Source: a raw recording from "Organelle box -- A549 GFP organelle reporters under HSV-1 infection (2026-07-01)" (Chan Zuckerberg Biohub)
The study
Live A549 human lung adenocarcinoma cells, each well carrying one GFP-tagged organelle marker, are left uninfected or infected with mCherry-tagged herpes simplex virus 1 (HSV-1) at MOI 3. They are imaged on a spinning-disk confocal every 3 h. The collection allows organelle markers to be compared with and without infection.

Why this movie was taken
It is one field of the uninfected control (well A5, 9 fields) for G3BP1, a marker for stress granules; infected fields of this marker are in well B5. Four panels show the same field. Top left: GFP-G3BP1, a maximum projection that may not span the cells' whole depth. Top right: label-free phase, one plane. Bottom left: the virus's mCherry channel, one plane; no virus was added here. Bottom right: Hoechst (DNA), one plane. There are only 7 frames, at 0, 3, 6, 9, 12, 15 and 18 h after virus was added to the infected wells; cells can move, divide or detach unseen between frames. 0.351 µm per pixel. Fluorescence is shown with fixed contrast and gamma 0.7, and the brightest parts can saturate. Bleaching, drift and focus are not corrected. Nobody chose this field for what it shows; fields of one well may overlap.

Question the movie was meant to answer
Without virus, how do the G3BP1 signal, the cells and their nuclei look over 18 h, as a baseline for the infected wells?

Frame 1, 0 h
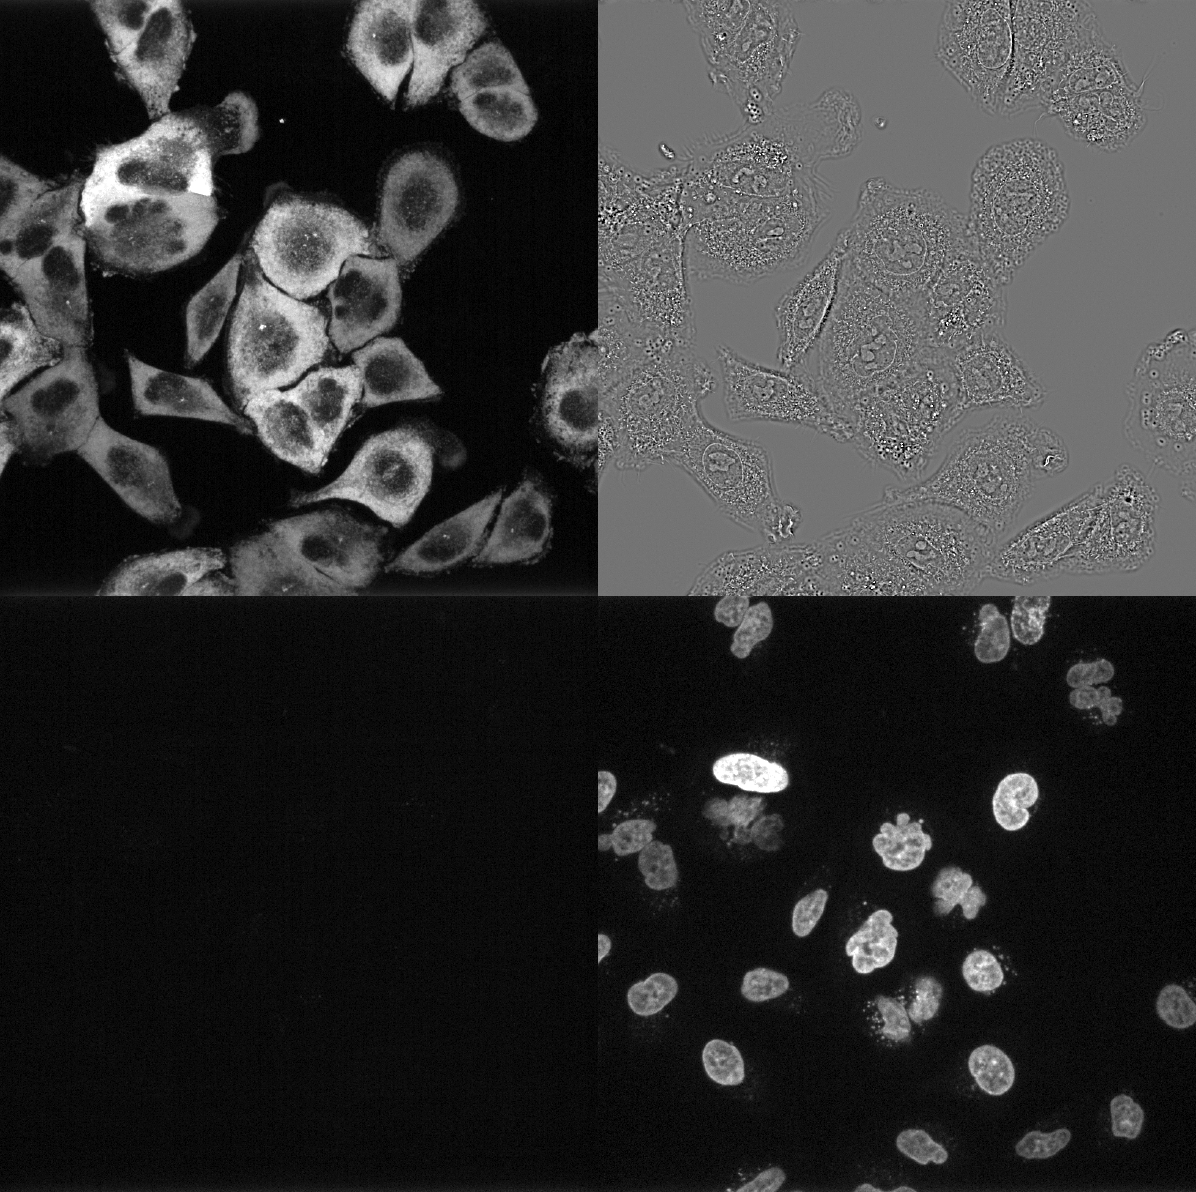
These A549 lung carcinoma cells are at rest with respect to stress granules: G3BP1 is spread through the cytoplasm and mostly kept out of the nuclei, which appear as darker ovals or lobed shapes. From other work, G3BP1 is an RNA-binding protein that stays soluble while ribosomes are translating. When initiation stalls, for example through eIF2α phosphorylation, untranslated mRNA is released and G3BP1 condenses with it into granules. Viral double-stranded RNA can trigger this through PKR, and HSV-1 is known to counteract that pathway, so these uninfected cells set the baseline for granules, shape and nuclei.

A few cells hold one or two small bright spots beside or over the nucleus, most clearly in the central cluster. They are too few to suggest a stress response, and could be small G3BP1 condensates or other tagged material. G3BP1 level differs severalfold between neighbours, probably reflecting uneven expression and cell thickness.

The cells are spread in loose islands with open space around them, and some extend thin, dim lobes at their edges. Several nuclei are deeply lobed or fragmented-looking, though their cells remain attached and spread, so this probably reflects the abnormal divisions of a cancer line rather than death. No rounded mitotic cell is evident, and the virus channel is dark, as expected.

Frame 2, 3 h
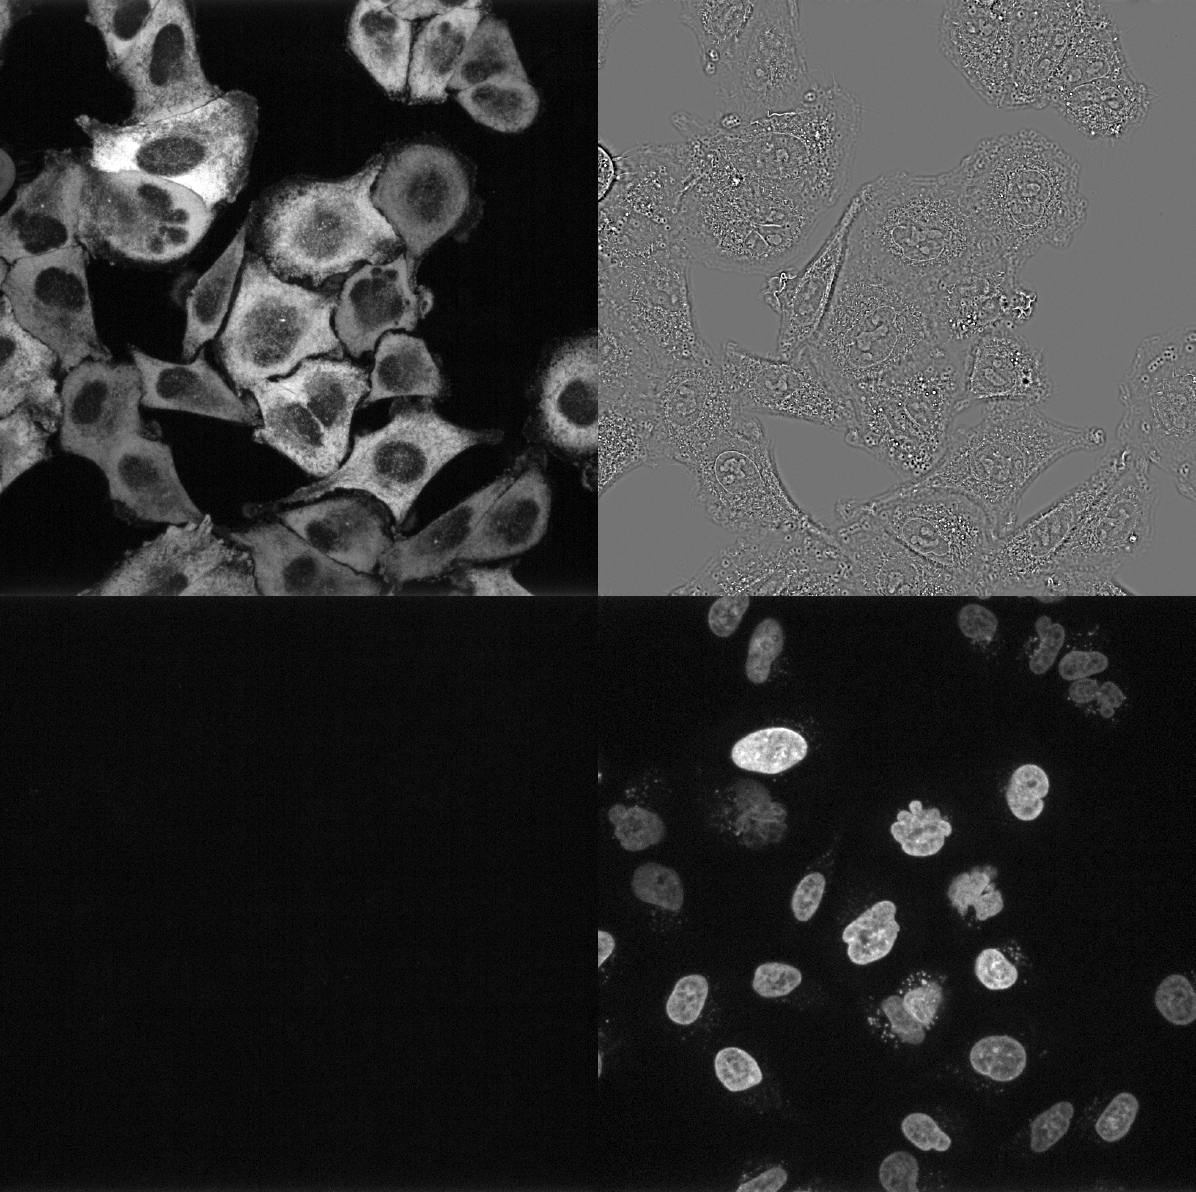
G3BP1 stays soluble over these 3 h: it remains diffuse in the cytoplasm, with no spread of granules, so nothing suggests a stress response that stalls translation. The large central cell still has a bright spot over its nucleus, probably the same small condensate or other tagged material, but such spots have not multiplied.

The visible change is movement. Neighbouring nuclei shift by different amounts and directions, some by about 10 µm, so the cells are migrating rather than the field simply drifting. The brightest cell's narrow lobe has become a broad spread edge, and a cell below the central cluster now extends several tapered processes, probably through actin-driven protrusion and new adhesion. One cluster cell has small vesicle-like protrusions at its edge, perhaps ruffles or blebs.

The flower-shaped nucleus keeps its lobes in a spread cell, supporting viable abnormality over apoptosis. A rounded cell, partly in view at the left edge, could be mitotic or loosely attached; its DNA is not visible.

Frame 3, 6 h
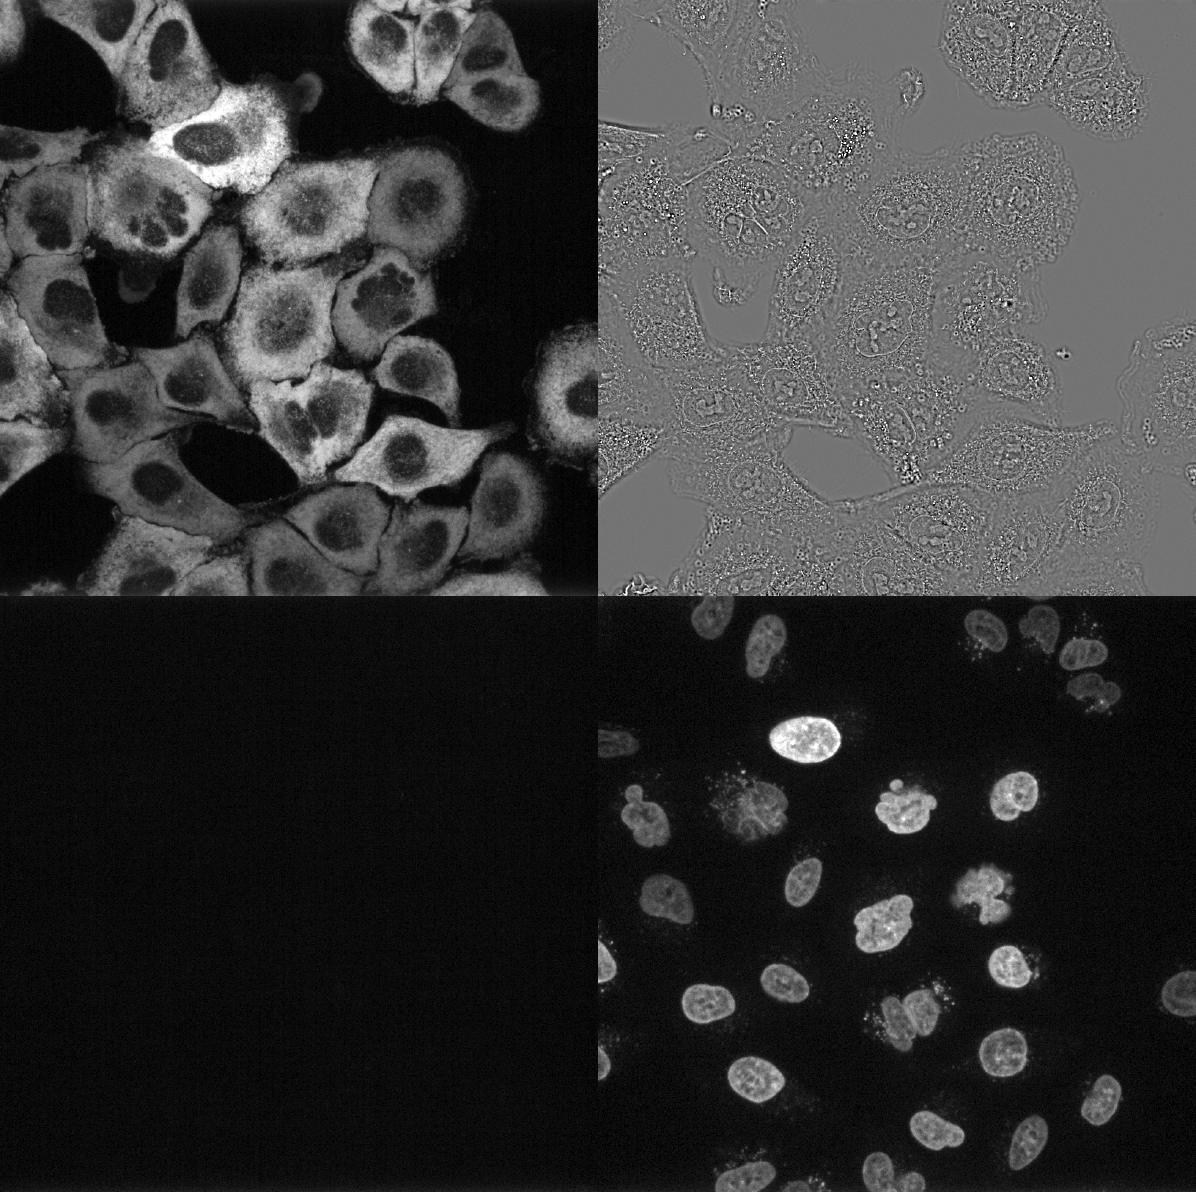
G3BP1 remains soluble at 6 h, again diffuse in the cytoplasm and low over nuclei, so there is still no sign of a broad translation block. The bright spot over the large central cell's nucleus has faded to at most a faint speck. It may have dissolved, dispersed or left the projected depth, and its loss argues against a growing stress granule.

The cells keep migrating and reshaping. The brightest cell's nucleus has moved about 13 µm and its old tail is gone, which suggests contractile retraction behind a spreading front. The process-bearing cell below the cluster has pulled in most of its arms but keeps one tapered end, while the narrow cell beside the cluster has broadened. The vesicle-like protrusions on the cluster cell are gone, favouring transient ruffles or blebs over the start of death.

Lobed nuclei persist in spread cells. A flat cell now occupies the left edge near where the rounded one was; whether it is the same cell respread is unclear.

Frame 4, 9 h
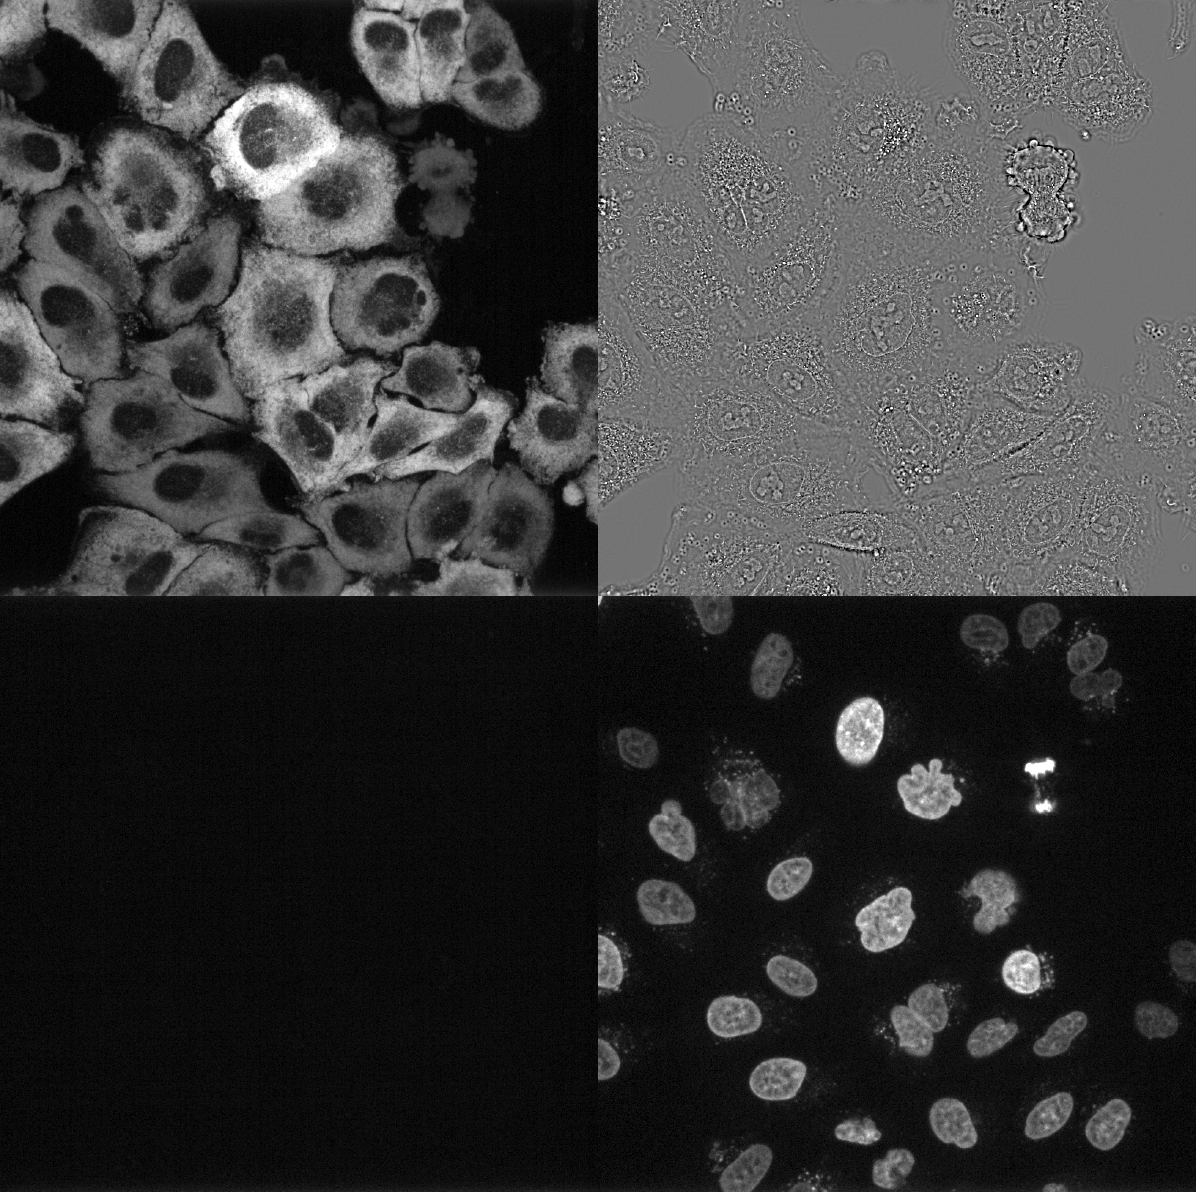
The uninfected population is proliferating, but not every division is clean. One cell at the edge of the central group is in late anaphase or early telophase: two compact DNA masses lie about 14 µm apart, with a furrow between them. A faint, narrow strand of DNA still spans part of that gap, so some chromatin is lagging or bridging. Its margin is blebbed, but the paired chromosomes and furrow favour division over apoptosis. Polar blebs probably relieve cortical pressure as the actomyosin ring constricts. Position and G3BP1 level suggest it was the spread, two-lobed-nucleus cell there at 6 h, which would support viability despite abnormal nuclear shape.

The bright tapered cell has been replaced by two neighbours of similar G3BP1 level, so one more division probably finished unseen. Another looks unfinished: in the large cell at the right edge, two smaller, dimmer nuclei sit either side of a cleft that fades before it crosses the shared cytoplasm.

G3BP1 stays diffuse, without a spread of granules, even in the dividing cell, where a dark slit marks one chromosome mass. The brightest cell has migrated again and now abuts or overlaps its neighbour, while the gap below the cluster has narrowed.

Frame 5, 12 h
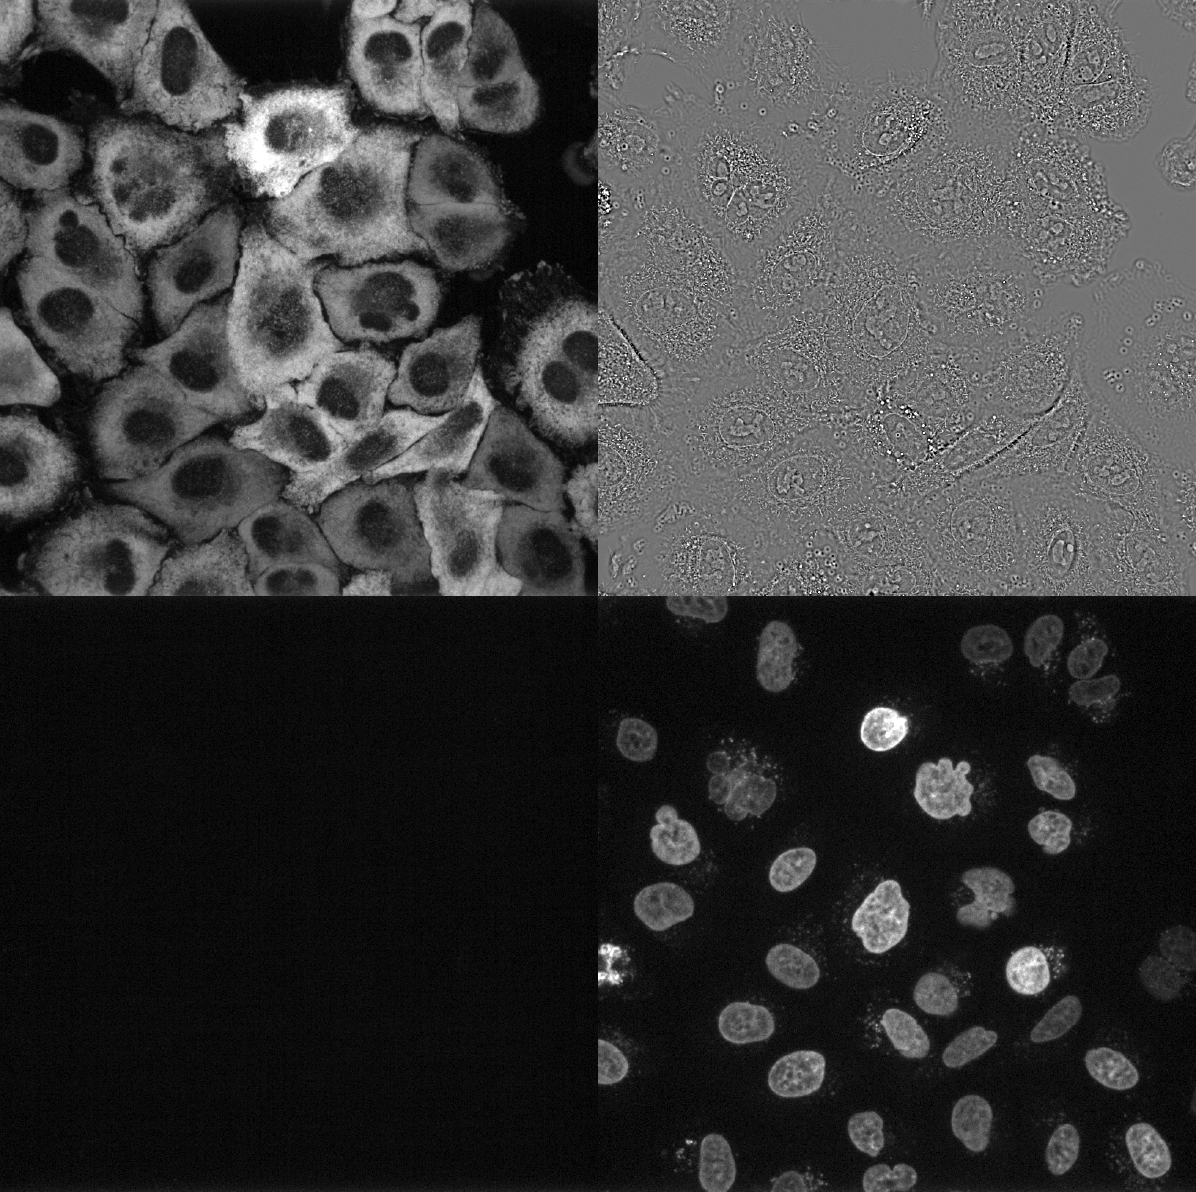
The division seen at 9 h has finished, leaving two viable daughters. Both have respread beside each other with a straight border between them, their nuclei have decondensed, and the blebs have mostly gone, which confirms division over apoptosis. G3BP1 is again diffuse in both and low over their nuclei. One nucleus is lobed, which could follow from the chromatin that lagged at 9 h.

The other pair has gone the opposite way. In the cell at the right edge the cleft seen at 9 h has vanished, and two nuclei now lie close together in one rounded, undivided cytoplasm. The cleavage furrow has probably regressed, leaving a binucleate cell, as happens in other cells when cytokinesis fails (PMC8699595); two overlapping neighbours remain possible.

Another cell, cut by the left edge, is most likely in mitosis. Its DNA is bright and condensed in two clumps roughly 8–10 µm apart, joined by a strand, and G3BP1 no longer outlines a nucleus, so the envelope has probably broken down. Its margin has pulled in, leaving fine retraction fibres. Anaphase with lagging chromatin fits, but the edge cut leaves prometaphase possible.

Growth and migration are closing the gaps. A cell with higher G3BP1 has probably moved up from the lower edge between two dimmer neighbours, and the overlapping pair in the cluster has separated.

Apart from a tiny spot or two in the brightest cell, granules remain absent, consistent with continuing translation.

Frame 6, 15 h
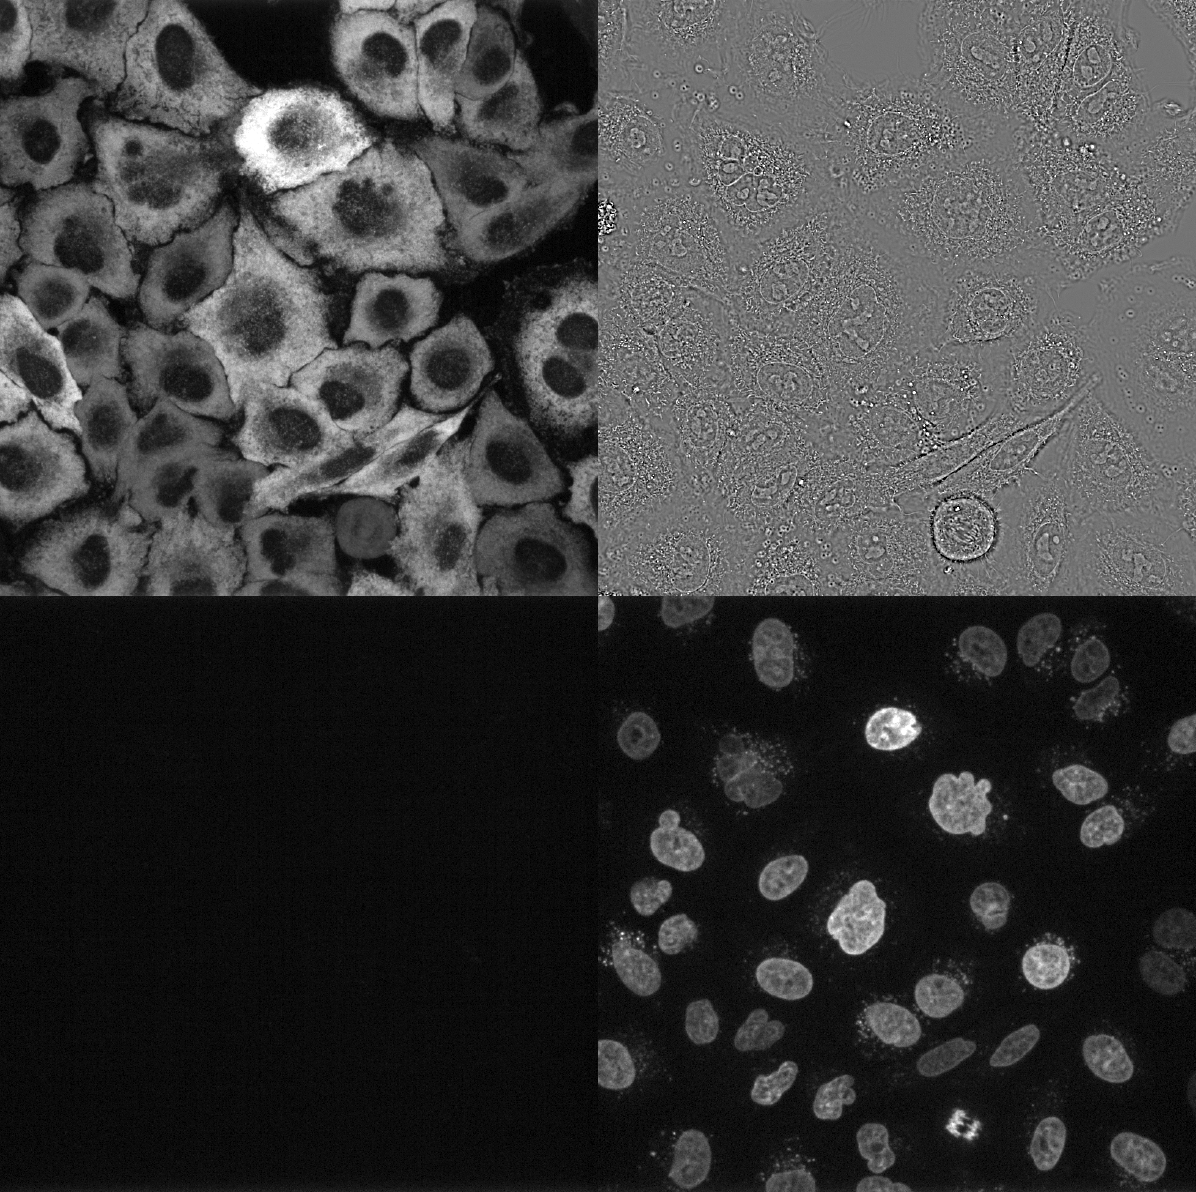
The culture is in a burst of division. A spread cell near the lower edge has rounded up within 3 h, and its condensed DNA lies in what look like two parallel bands about 6 µm apart, suggesting early anaphase, though a tilted metaphase plate is possible. G3BP1 fills this cell evenly apart from fainter mottling over the chromosomes, as expected once the nuclear envelope breaks down, and forms no granules.

Three more divisions probably finished unseen among nearby cells: three larger nuclei at 12 h have become six smaller ones in cells of similar G3BP1 level. Several of these are notched or lobed, so irregular nuclei are again arising in spread, living cells. The left-edge mitotic cell has been replaced by a spread cell with high G3BP1 and an intact nucleus, beside another of similar level that the edge cuts off. They are probably its two daughters, which favours mitosis over death.

The two nuclei at the right edge still share undivided cytoplasm, supporting a lasting binucleate cell after failed cytokinesis. The daughters of the 9 h division have spread toward a newly arrived neighbour, narrowing the gap. G3BP1 stays diffuse throughout.

